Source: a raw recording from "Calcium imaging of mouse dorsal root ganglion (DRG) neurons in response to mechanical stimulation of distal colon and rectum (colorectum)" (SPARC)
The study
The authors image mouse dorsal root ganglia (DRG, T12 to S1) ex vivo, still connected to the distal colon and rectum (colorectum), to characterise how colorectal sensory neurons respond to mechanical, osmotic and inflammatory stimuli and where in the ganglia they lie.

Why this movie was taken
It records one S1 ganglion of mouse 20200923 (saline group; sex and age not given) during, according to the file name, graded colorectal distension (steps from 15 to 60 mmHg). VGLUT2 sensory neurons express GCaMP6f, brighter when calcium rises. Only a small share of a ganglion's neurons serve the colon. Left: widefield fluorescence, reduced in size. Right: the same field, aligned, showing each spot's rise over its baseline relative to its surroundings (black none, white 14%), lightly smoothed in space and time. The right panel hides changes shared by the whole field; focus shifts, movement or drifting debris can light it up, and rings or crescents during tissue shifts are probably dust. One frame in 7 of 1225 was kept (175), so brief events may be missed. No time stamps (complete recordings in this series last about 30 to 35 s); stimulus onsets and scale are not recorded.

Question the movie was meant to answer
Do any neurons in this ganglion change their calcium signal during colorectal distension, and if so which, when and for how long?

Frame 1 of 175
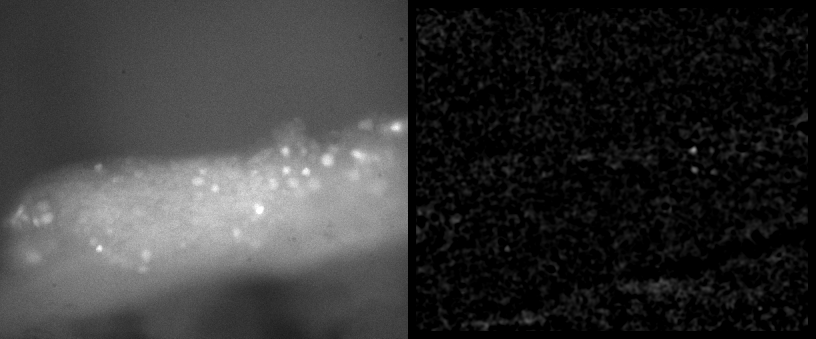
An S1 dorsal root ganglion houses the cell bodies of sensory neurons whose axons split, one branch running to peripheral targets and the other to the spinal cord. At this level, some colorectal afferents are known to travel in the pelvic nerve. When the gut wall stretches, mechanically gated channels in their endings depolarise the membrane and trigger spikes; spikes that invade the soma open voltage-gated calcium channels, and GCaMP6f in the VGLUT2 neurons brightens as calcium enters. Brightening is fast, while the fall is slower because calcium must be pumped out and buffered. Distension therefore asks which somata receive spikes, at what pressure, and whether they adapt or keep firing.

For now the ganglion looks largely quiet. A few dozen round somata stand out from hazy, out-of-focus tissue, clustered along one margin and at the tapered end. Their steady brightness cannot by itself be read as activity, since it mixes sensor expression, depth and resting calcium; the brightest may also be stressed cells. Two or three small somata in the marginal cluster sit slightly above baseline, perhaps through weak ongoing activity, early bleaching or a small focus difference. No neuron shows a strong rise, and nothing yet identifies a colonic afferent.

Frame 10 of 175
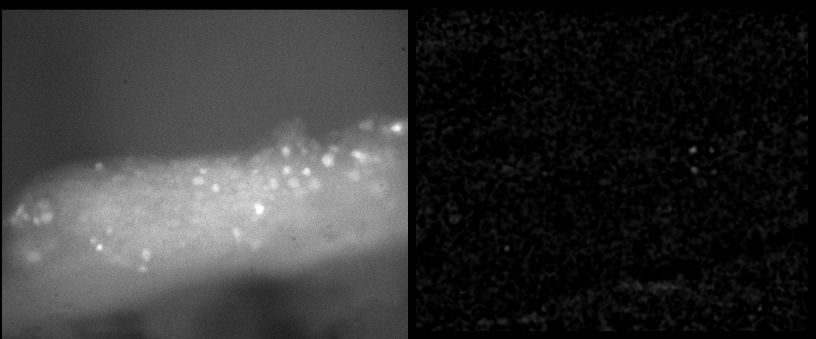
No neuron has begun a clear response, so the ganglion remains close to rest. The same two or three small marginal somata stay slightly above baseline, with a fainter one near the opposite margin, and all show no onset or stepwise rise, only a slight dimming by the end. If their axons had just delivered a burst of spikes, I would expect a sharp rise followed by a slower fall. A small, nearly flat excess fits early bleaching or a slight focus difference better, although slow decay of calcium from activity before the recording cannot be excluded.

At the end of the interval the ganglion shifts as a whole: the alignment now leaves an empty strip at the edge of the field while the somata keep their relative positions. Since the ganglion is still attached to the colorectum, filling of the gut could be tugging on it, but bath or stage movement would look the same. The faint band along the lower tissue edge fades with this shift, so it is probably not neuronal calcium.

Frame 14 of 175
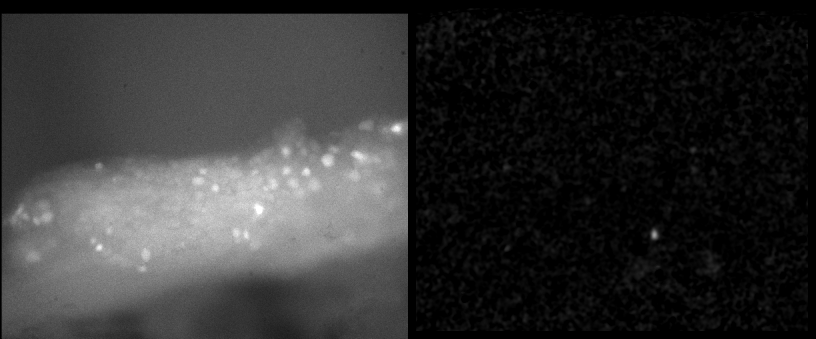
One small neuron deep in the ganglion, away from the marginal cluster, now brightens alone and is the first candidate responder. It is barely detectable about halfway through the interval, then climbs over the next two frames, probably within about half a second, and is still rising at the end. A second soma becomes distinct beside a neighbour that was already visible. A steep, single-cell rise is what I would expect if a spike burst invaded this soma and opened its calcium channels, perhaps because distension had begun to excite its ending, though neither the stimulus onset nor its colonic target is shown.

The main caution is focus: the ganglion shifts further just beforehand, and several somata look crisper. However, sideways movement has nearly stopped while this cell keeps brightening, and its neighbours show no comparable rise, which favours calcium. A later fall without tissue movement would strengthen that reading. The diffuse patches nearby are probably shift-related. The marginal somata continue to fade, so they still show no response.

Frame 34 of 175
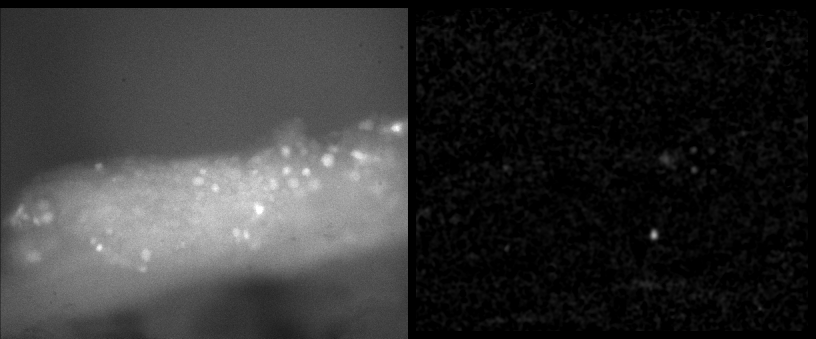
The small deep neuron reaches its peak early in the interval, then holds calcium high for about three and a half seconds, dimming only slightly at the end. In the same kind of preparation, somatic GCaMP6f follows single spikes up to about 4 Hz and fuses at higher rates (PMC6513768), so this smooth plateau probably means continued firing, as in a slowly adapting afferent. The tissue stays still through most of the plateau, yet a lasting focus change from the earlier shift could also give a steady excess.

Beside the marginal cluster, a broader, dimmer patch emerges midway, builds over about a second and holds until the end. Because it starts while the tissue is still, it may be a second neuron lying out of focus, activated later, though drifting debris is possible. A soma at the far edge of the field also gains a few per cent slowly, close to the noise, so a weakly driven third neuron is possible.

At the end the ganglion moves partly back, and the marginal somata regain their faint excess together. That supports focus rather than firing for them, and makes the responder's slight dimming unsafe to read as calcium clearance.

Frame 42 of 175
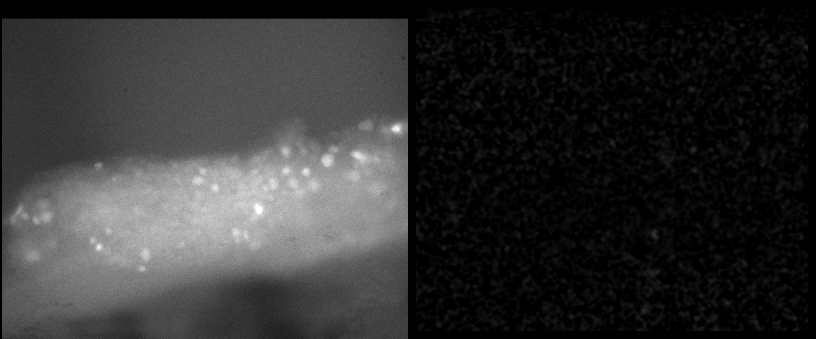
The small deep neuron loses most of its calcium signal, probably because its firing has stopped or slowed sharply. It dims steadily from the start of the interval over about a second and a half, a plausible pace for GCaMP6f once calcium entry ends and pumps clear the soma, though some excess may remain in the raw image. The axon may have adapted, or a pressure step may have ended; the recording cannot say which.

The fall starts while the ganglion drifts back toward its earlier position, so focus could contribute. At the end, however, the ganglion moves outward again and this neuron regains only a trace, at the limit of the noise. That favours a real calcium transient, though the new focus may not match the plateau's.

The marginal somata behave differently: they keep their faint excess through most of the drift and lose it with the outward shift, as expected from focus. The diffuse patch beside them fades early and remains only a possible second neuron.

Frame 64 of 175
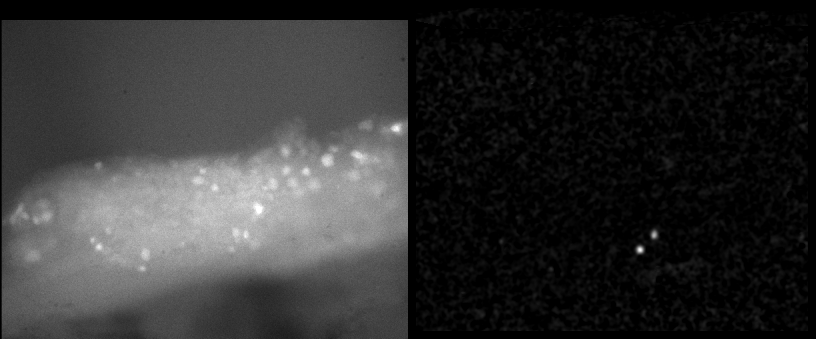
The small deep neuron fires again and a second neuron close beside it joins in, so two candidate responders are now active. The first regains strong calcium in well under a second, then declines slowly over about three seconds, by roughly a fifth, as expected if a burst gives way to slower, adapting discharge. Its neighbour starts nearly a second later, is weak at first, and climbs over about three and a half seconds until it outshines the first, appearing as a new small soma in the raw image. This gradual recruitment would fit a higher-threshold or slowly building afferent, perhaps as pressure rises, but the pressure is not shown.

The ganglion is nearly still while the two cells change in opposite directions, which argues against a shared focus change. Still, the first neuron's two rises both followed an outward shift: distension may cause both, or focus may add to the onset. The diffuse patch by the marginal cluster also returns in place and weakens, making drifting debris less likely; an out-of-focus neuron or the shift remains possible. The soma at the far edge again gains a few per cent while the tissue is still, still too faint to be certain. The marginal somata stay quiet.

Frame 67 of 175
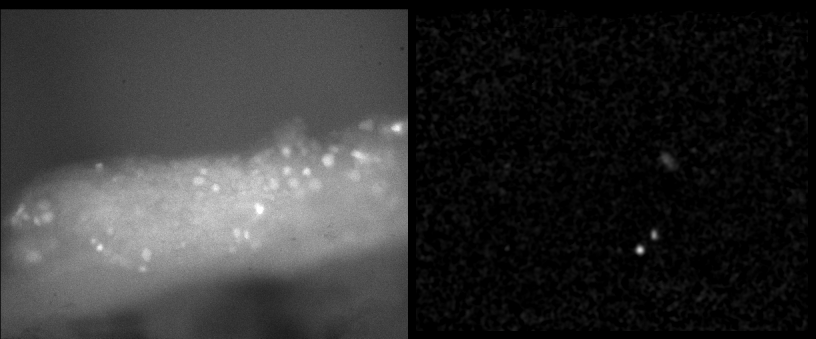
The two deep neurons keep their calcium high, so both are probably still firing. The later-recruited neuron stays the brighter and has stopped climbing, as if calcium entry now roughly balances clearance, while the first continues its slow decline. Both look slightly dimmer at the end.

The main change is beside the marginal cluster, where the broad, dim patch returns for a third time. It builds over about half a second, mostly while the ganglion is still. Repeated appearance in the same place strengthens the case for a deeper, out-of-focus neuron firing in separate bursts, since drifting debris would be unlikely to return to one spot. Scattering tissue would spread its light this way, although no distinct soma can be seen there.

In the last frame the ganglion starts moving back, so the patch's elongated shape and the pair's small dimming may be partly due to movement. The first neuron's earlier fall began with a similar return, so the next frames will test that link.

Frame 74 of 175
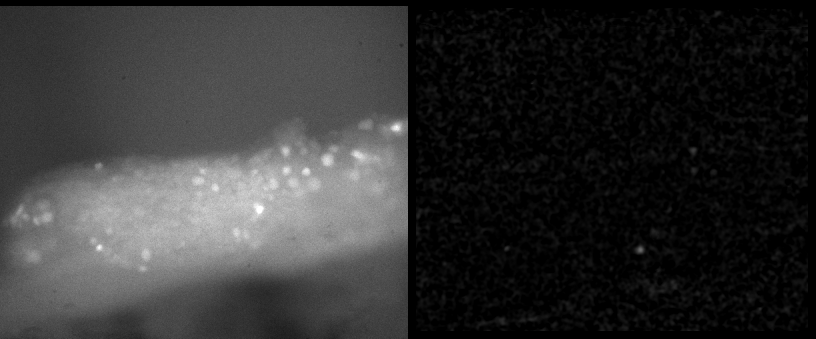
Both deep neurons are losing calcium together, probably because their firing has stopped or dropped sharply. Over about 1.4 seconds, the first fades to a trace and its soma dims in the raw image, while the later-recruited, brighter neuron falls to roughly half. That difference could reflect a higher starting level, slower clearance or a few remaining spikes. The diffuse patch beside the marginal cluster fades over about the same second, so all three candidates lose their activity at nearly the same time, as expected if a shared drive such as gut pressure fell.

The predicted link with movement recurs: this decline, like the earlier one, accompanies the ganglion's return. Most of the movement comes early while the neurons keep dimming, which favours calcium clearance, but focus still contributes: four marginal somata regain a faint excess together, then weaken, and the lower tissue edge lights up. Released distension could both slacken the tissue and silence the afferents, but the frames cannot separate this from refocusing.

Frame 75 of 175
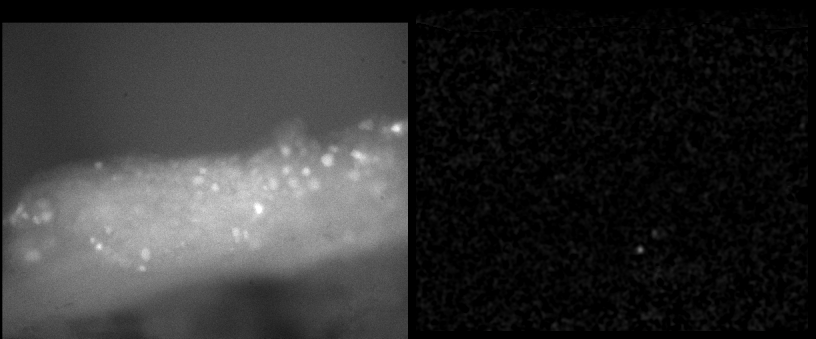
Neither deep neuron starts a new response in this single step of roughly 0.2 s, even though the ganglion jumps outward again. The later-recruited neuron keeps its modest excess and the first stays a faint trace, so calcium is probably still being cleared, or held slightly up by a few spikes. The diffuse patch beside the marginal cluster stays dark.

The jump is a useful test. The wider empty strips show the shift, and several small somata look crisper, so focus changed too. The faint excess of the marginal somata and of the lower tissue edge disappears at once, as expected if it came from focus. Had refocusing alone produced the first neuron's earlier plateaus, it might have brightened just as abruptly, and it does not, though this position may not match the earlier ones. Its two previous rises followed such shifts after a delay, so a renewed climb while the tissue is still would favour spiking, perhaps driven by another pressure step.

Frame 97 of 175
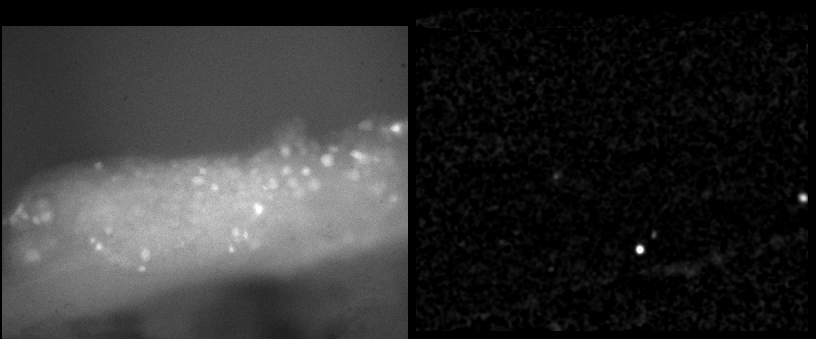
Distension, or whatever drives these bursts, now strongly excites a third neuron at the far edge of the field, while the two deep neurons fire again. The first regains calcium within under a second of the outward jump, then slowly fades to about half, for the third time, as an adapting afferent would. The later-recruited neuron climbs faster and higher than before: it makes most of its rise within about 1.5 s, then keeps gaining slowly in the raw image, though the display ceiling hides this. Its firing is therefore probably sustained. Its quicker rise could reflect a stronger stimulus, or simply leftover calcium.

The far-edge neuron is probably not newly recruited: its place gained a few per cent during each of the two earlier outward shifts. Now it builds over about four seconds to roughly three times that, and its soma, barely visible before, stands out in the raw image. A stronger input to an already responsive afferent fits this better than a threshold first crossed now, though the pressure is unknown.

The ganglion is almost still after the first half-second or so, while one neuron falls and others rise. This meets the test set earlier and favours spiking over refocusing. The faint band along the lower tissue edge probably reflects the shift.

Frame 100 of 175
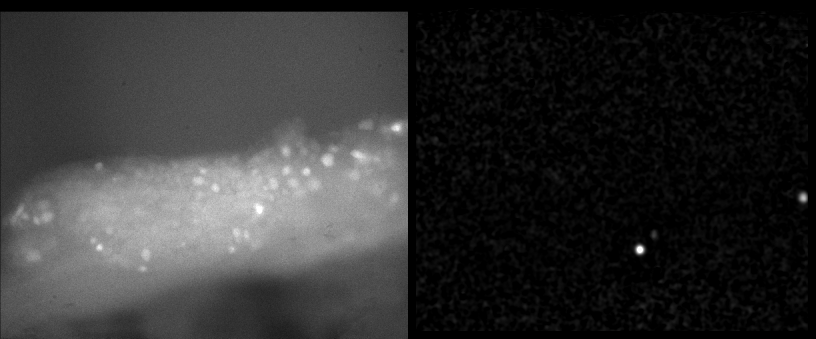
The later-recruited deep neuron holds its high calcium, so it is probably still firing, while its neighbour, the first responder, lingers as a weak, slowly fading trace, as expected if it has largely adapted. The far-edge neuron stops climbing and dims slightly in the last frame. Its spiking may be slowing, but it sits at the border of the field and the ganglion moves just then, so this is not yet a clear fall.

In that final step of roughly 0.2 s the ganglion moves partly back, as it did when the earlier responses ended. The brightest neuron does not drop with it, so this displacement alone does not abolish its signal, although a small loss could be hidden above the display's 14% ceiling. The lower tissue edge and a faint marginal spot lose their excess around the movement, which fits focus. If a drive such as gut pressure has just fallen, calcium should decline over the next second.

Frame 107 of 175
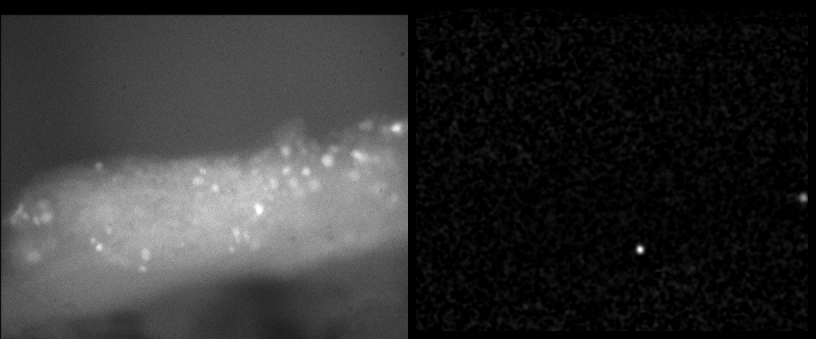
The three responding neurons are now losing calcium together, as predicted if a shared drive such as gut pressure had fallen. The first responder's weak trace sinks into the noise within about half a second. The far-edge neuron dims steadily over roughly a second but keeps well over half of its signal, and its soma fades in the raw image; its smeared shape is probably movement at the field border. The later-recruited neuron loses about 40% in the raw image and stays clearly above baseline. It started highest, partly above the display ceiling, so it would take longest to clear, although a few remaining spikes could also hold it up.

The ganglion drifts back through most of this decline, so focus may contribute. In the last step it starts outward again, and the faint marginal spots and lower tissue edge vanish at once, yet none of the three neurons clearly rebounds. That favours calcium clearance. Earlier jumps preceded new bursts, so a fourth may follow.

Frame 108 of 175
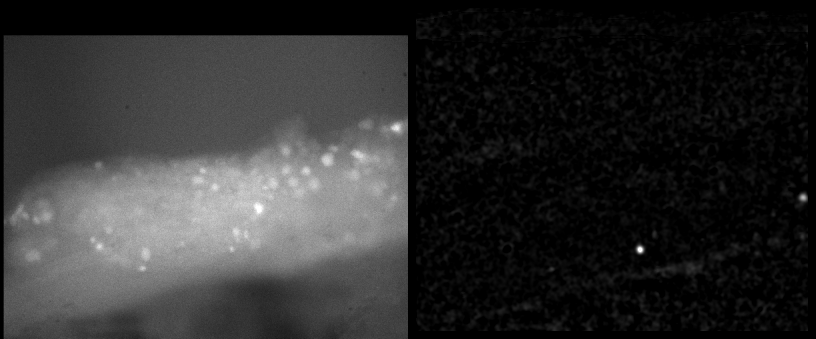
None of the three neurons has clearly started a fourth burst in this step of roughly 0.2 s. The later-recruited deep neuron keeps its excess almost unchanged, the first responder stays lost in the noise, and the far-edge neuron looks more compact and perhaps slightly brighter. That last change is too small to call renewed firing, since the ganglion moves again and this soma sits at the field border.

The outward shift continues, shown by the wider empty strip, and small somata including the later-recruited one look crisper. The lower tissue edge now lights up faintly as a long band, unlike a cell, so movement or focus explains it better than calcium. If gut filling is pulling on the ganglion, the endings may only now be starting to stretch, and somatic calcium would lag. In earlier cycles the first neuron climbed within about a second of such a shift, so its return once the tissue settles is the thing to watch for.

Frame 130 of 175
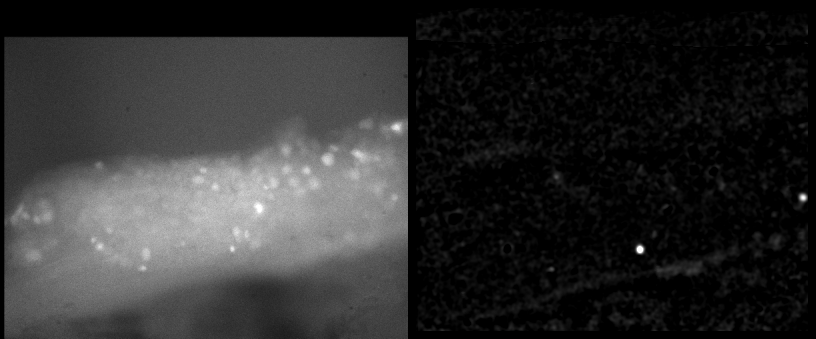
The fourth burst arrives as anticipated: whatever drives these neurons, probably another distension step, reactivates the two deep ones. The first responder regains calcium within about 0.7 s, to nearly the peak of the previous burst, then fades to a trace over the next three seconds while its neighbour stays high. It kept almost all its signal through the first burst, about four fifths through the second and half through the third, so its fading is deepening from burst to burst. The later-recruited neuron reaches a strong plateau within about a second and stays flat in the raw image, so it is probably still firing. One drive could thus produce two outputs, from a faster- and a slower-adapting afferent.

The far-edge neuron stays active and brightens by about half over two seconds without repeating its four-second build-up, perhaps because calcium had not fully cleared. A faint spot near the upper margin emerges late; its place also brightened faintly late in the previous burst, so a dim, deep neuron is possible.

The ganglion moves only slightly and the lower tissue edge stays lit, so the focus offset persists. The first neuron's fall during that offset favours adaptation over refocusing.

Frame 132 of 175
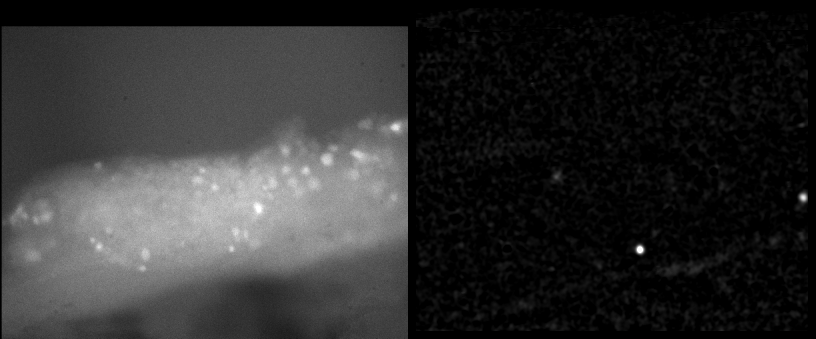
The fourth burst now appears to be nearing its end, though only the first responder has clearly stopped signalling. Its weak trace sinks into the noise, already fading while the ganglion is still, which fits the end of an adapting discharge better than refocusing. The later-recruited neuron keeps a strong calcium signal and is probably still firing; its spot looks marginally smaller, a change too slight to call clearance. The far-edge neuron also stays active and perhaps dims a little. The faint spot near the upper margin persists in place, but is still too weak to count as a recruit.

In the last step the ganglion moves partly back, and the lower tissue edge loses much of its excess at once, as expected from movement or focus. Earlier returns came just before the neurons lost calcium. If gut pressure has just fallen, the two bright neurons should fade over the next second or so, as GCaMP6f and calcium clearance lag behind the last spikes.

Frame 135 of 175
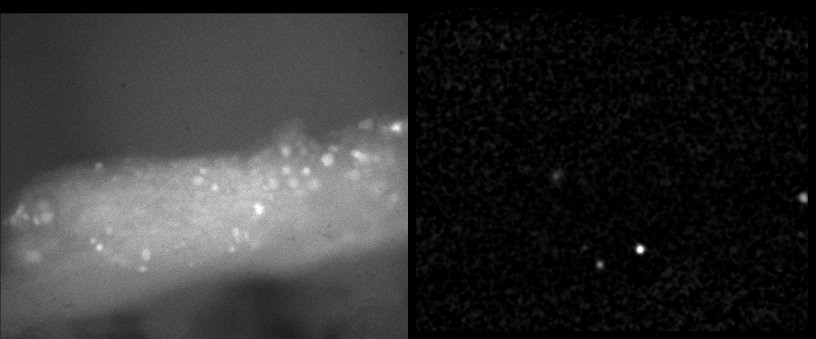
The far-edge neuron is now losing calcium, as predicted if a shared drive such as gut pressure had fallen. It dims over roughly 0.6 s, although movement at the field border could contribute. The later-recruited deep neuron looks unchanged only because it sits near the display ceiling; in the raw image it has begun to fall, by about a sixth. The expected common decline has therefore started.

Meanwhile a small spot between this neuron and the lower margin brightens, going from near noise to a modest signal. It begins as the ganglion moves back, when marginal somata have repeatedly regained excess through focus, but it keeps climbing steeply in the raw image as the movement slows and already exceeds what those somata regain. Calcium is therefore the better explanation. Release of pressure could have triggered it, or the last stretch could have excited it with a long delay: in another recording of this ganglion at a different focus, the same soma started about 0.8 s before the return.

The dim spot near the upper margin persists after the lower tissue edge has lost its excess, so it looks less like noise, but it remains unproven as a neuron.

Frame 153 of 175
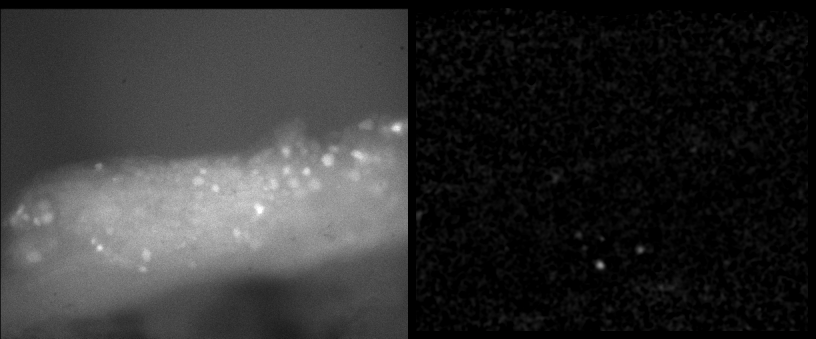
A fourth neuron, the small soma near the lower margin, now produces its own calcium transient while the distension-like responses wind down. It climbs to a strong peak within about 1.5 s, holds roughly a second, then falls to about half, and its soma appears in the raw image. The ganglion moves mainly early and is nearly still during the later plateau and fall, so spiking explains this better than focus. Because it rises as the others fall, it may be an afferent that fires after release, one excited late by the last and largest stretch, or one with unrelated activity. It stayed silent through every earlier shift and return, so a consistent off-response is unproven.

The later-recruited neuron keeps losing calcium, declining steadily over more than three seconds to about a third of its peak. That is slow for clearance alone, so firing probably tailed off. The far-edge neuron fades into noise over about three seconds, supporting the predicted loss of drive. The spot near the upper margin dims only by about a third and remains unproven as a neuron. At the very end two neighbouring somata show faint traces.

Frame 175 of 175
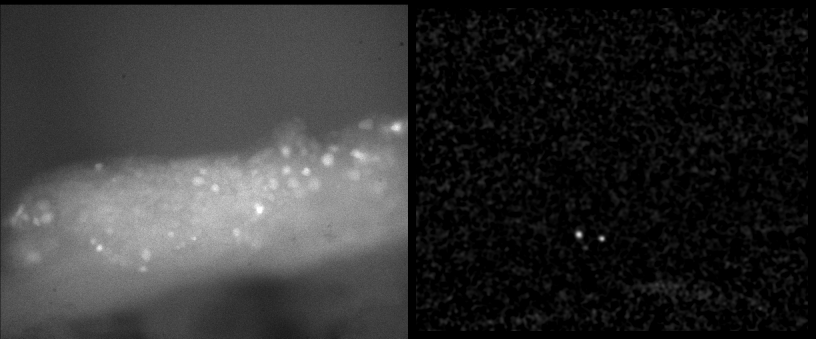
Two small neighbouring somata deep in the ganglion now carry the activity, probably firing repeatedly, while the fourth neuron falls silent. Both rise together from faint traces to strong signals in just over a second, appear in the raw image, and stay active to the end, about three seconds later. Each dips and recovers, and their second peaks do not coincide, as separate spike bursts would give. The fourth neuron and the residual signal of the later-recruited neuron clear within about two seconds. The pair lies in a different part of the ganglion from the earlier deep pair and was silent throughout their bursts, so these are two new active neurons.

The ganglion is nearly still as the pair rises and moves further back only afterwards, when faint marginal spots and the lower edge brighten. Opposite changes at the same focus favour calcium, and this onset lacks the outward shift that preceded earlier bursts. The pair could respond to falling pressure, gut contraction or unrelated input.

Overall, a few neurons show distinct transients lasting seconds. Three of them follow outward shifts that grow from first to fourth and last about five seconds each, as a graded series of pressure steps would, so they are probably distension-sensitive; without a pressure trace or a label, their colonic origin stays unproven.

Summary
Sensory somata in the ganglion gain calcium when spikes from peripheral endings invade them, and GCaMP6f in the VGLUT2 neurons reports it. Times assume about 0.2 s per kept frame. The ganglion was quiet for about 2 s, then moved outward at frames 9, 42, 75 and 107 (about 2, 8, 15 and 21 s) and began returning at 34, 67, 100 and 132. Each shift lasted about 5 s and was larger than the last, the fourth about 2.5 times the first. This matches the 5-s steps of 15, 30, 45 and 60 mmHg this preparation has been given before (PMC6513768). Two other S1 distension recordings move on nearly the same schedule and a mucosal-shear recording does not, so the movement probably marks the pressure steps.

One small deep neuron brightened after every outward movement. A neighbour joined from the second and outshone it. A far-edge neuron responded faintly in the first two and strongly in the last two. All three lost calcium around the third and fourth returns. A fourth neuron peaked around frames 141 to 147, and two new adjacent somata rose last and were still bright at frame 175. Most visible somata never responded; small excesses in the marginal cluster follow focus.

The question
Yes, a few neurons change calcium, very probably with distension. The first deep neuron responded four times, for about 5 to 6 s each (about frames 11–41, 43–74, 76–103, 109–132). Its neighbour was active from about 46 to 160, dipping between steps. The far-edge neuron was weakly active at about 17–36 and 46–68, then strongly from 77 to 150 with a dip near 106. The fourth neuron (about 132–160) and the final pair (from about 153) fired around or after the last return. Focus alone cannot explain this: neurons rose and fell in opposite directions while the tissue was still, and the first and far-edge neurons also responded to repeated outward shifts in a second recording at another focus. No pressure trace or colonic label exists, so origin stays unproven, and tension on the nerve itself could contribute.

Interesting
1. The neurons encode the series differently. The first responds from the first step, as low-threshold muscular afferents do; its neighbour starts at the second, as high-threshold ones do (classes in PMC6513768); the far-edge neuron responds weakly at first and about three times more strongly from the third. Fairly sure of the pattern; unsure of thresholds, since steps always rise, repetition could sensitise endings, and the neighbour was not detected in the second recording. Test: randomise steps with pressure recorded.

2. The first neuron fades more within each successive step, ending at about 93%, 78%, 55% and 42% of its peak, while its neighbour holds. In the second recording its peaks also shrank. It may be an afferent whose adaptation accumulates or deepens with pressure. Fairly sure of the fading, unsure of the mechanism. Test: repeat one pressure with short and long rests, recording the axon.

3. The fourth neuron fired only around the end of the largest step. In the second recording the same soma did so again, starting about 0.8 s before the return, so a pure release response is unlikely; a long-delay, very high-threshold response or one to gut contraction fits better. The final pair did not repeat there and may be unrelated. Moderately sure. Test: lengthen the 60 mmHg step, with and without a smooth-muscle blocker, and retrogradely label colonic afferents.

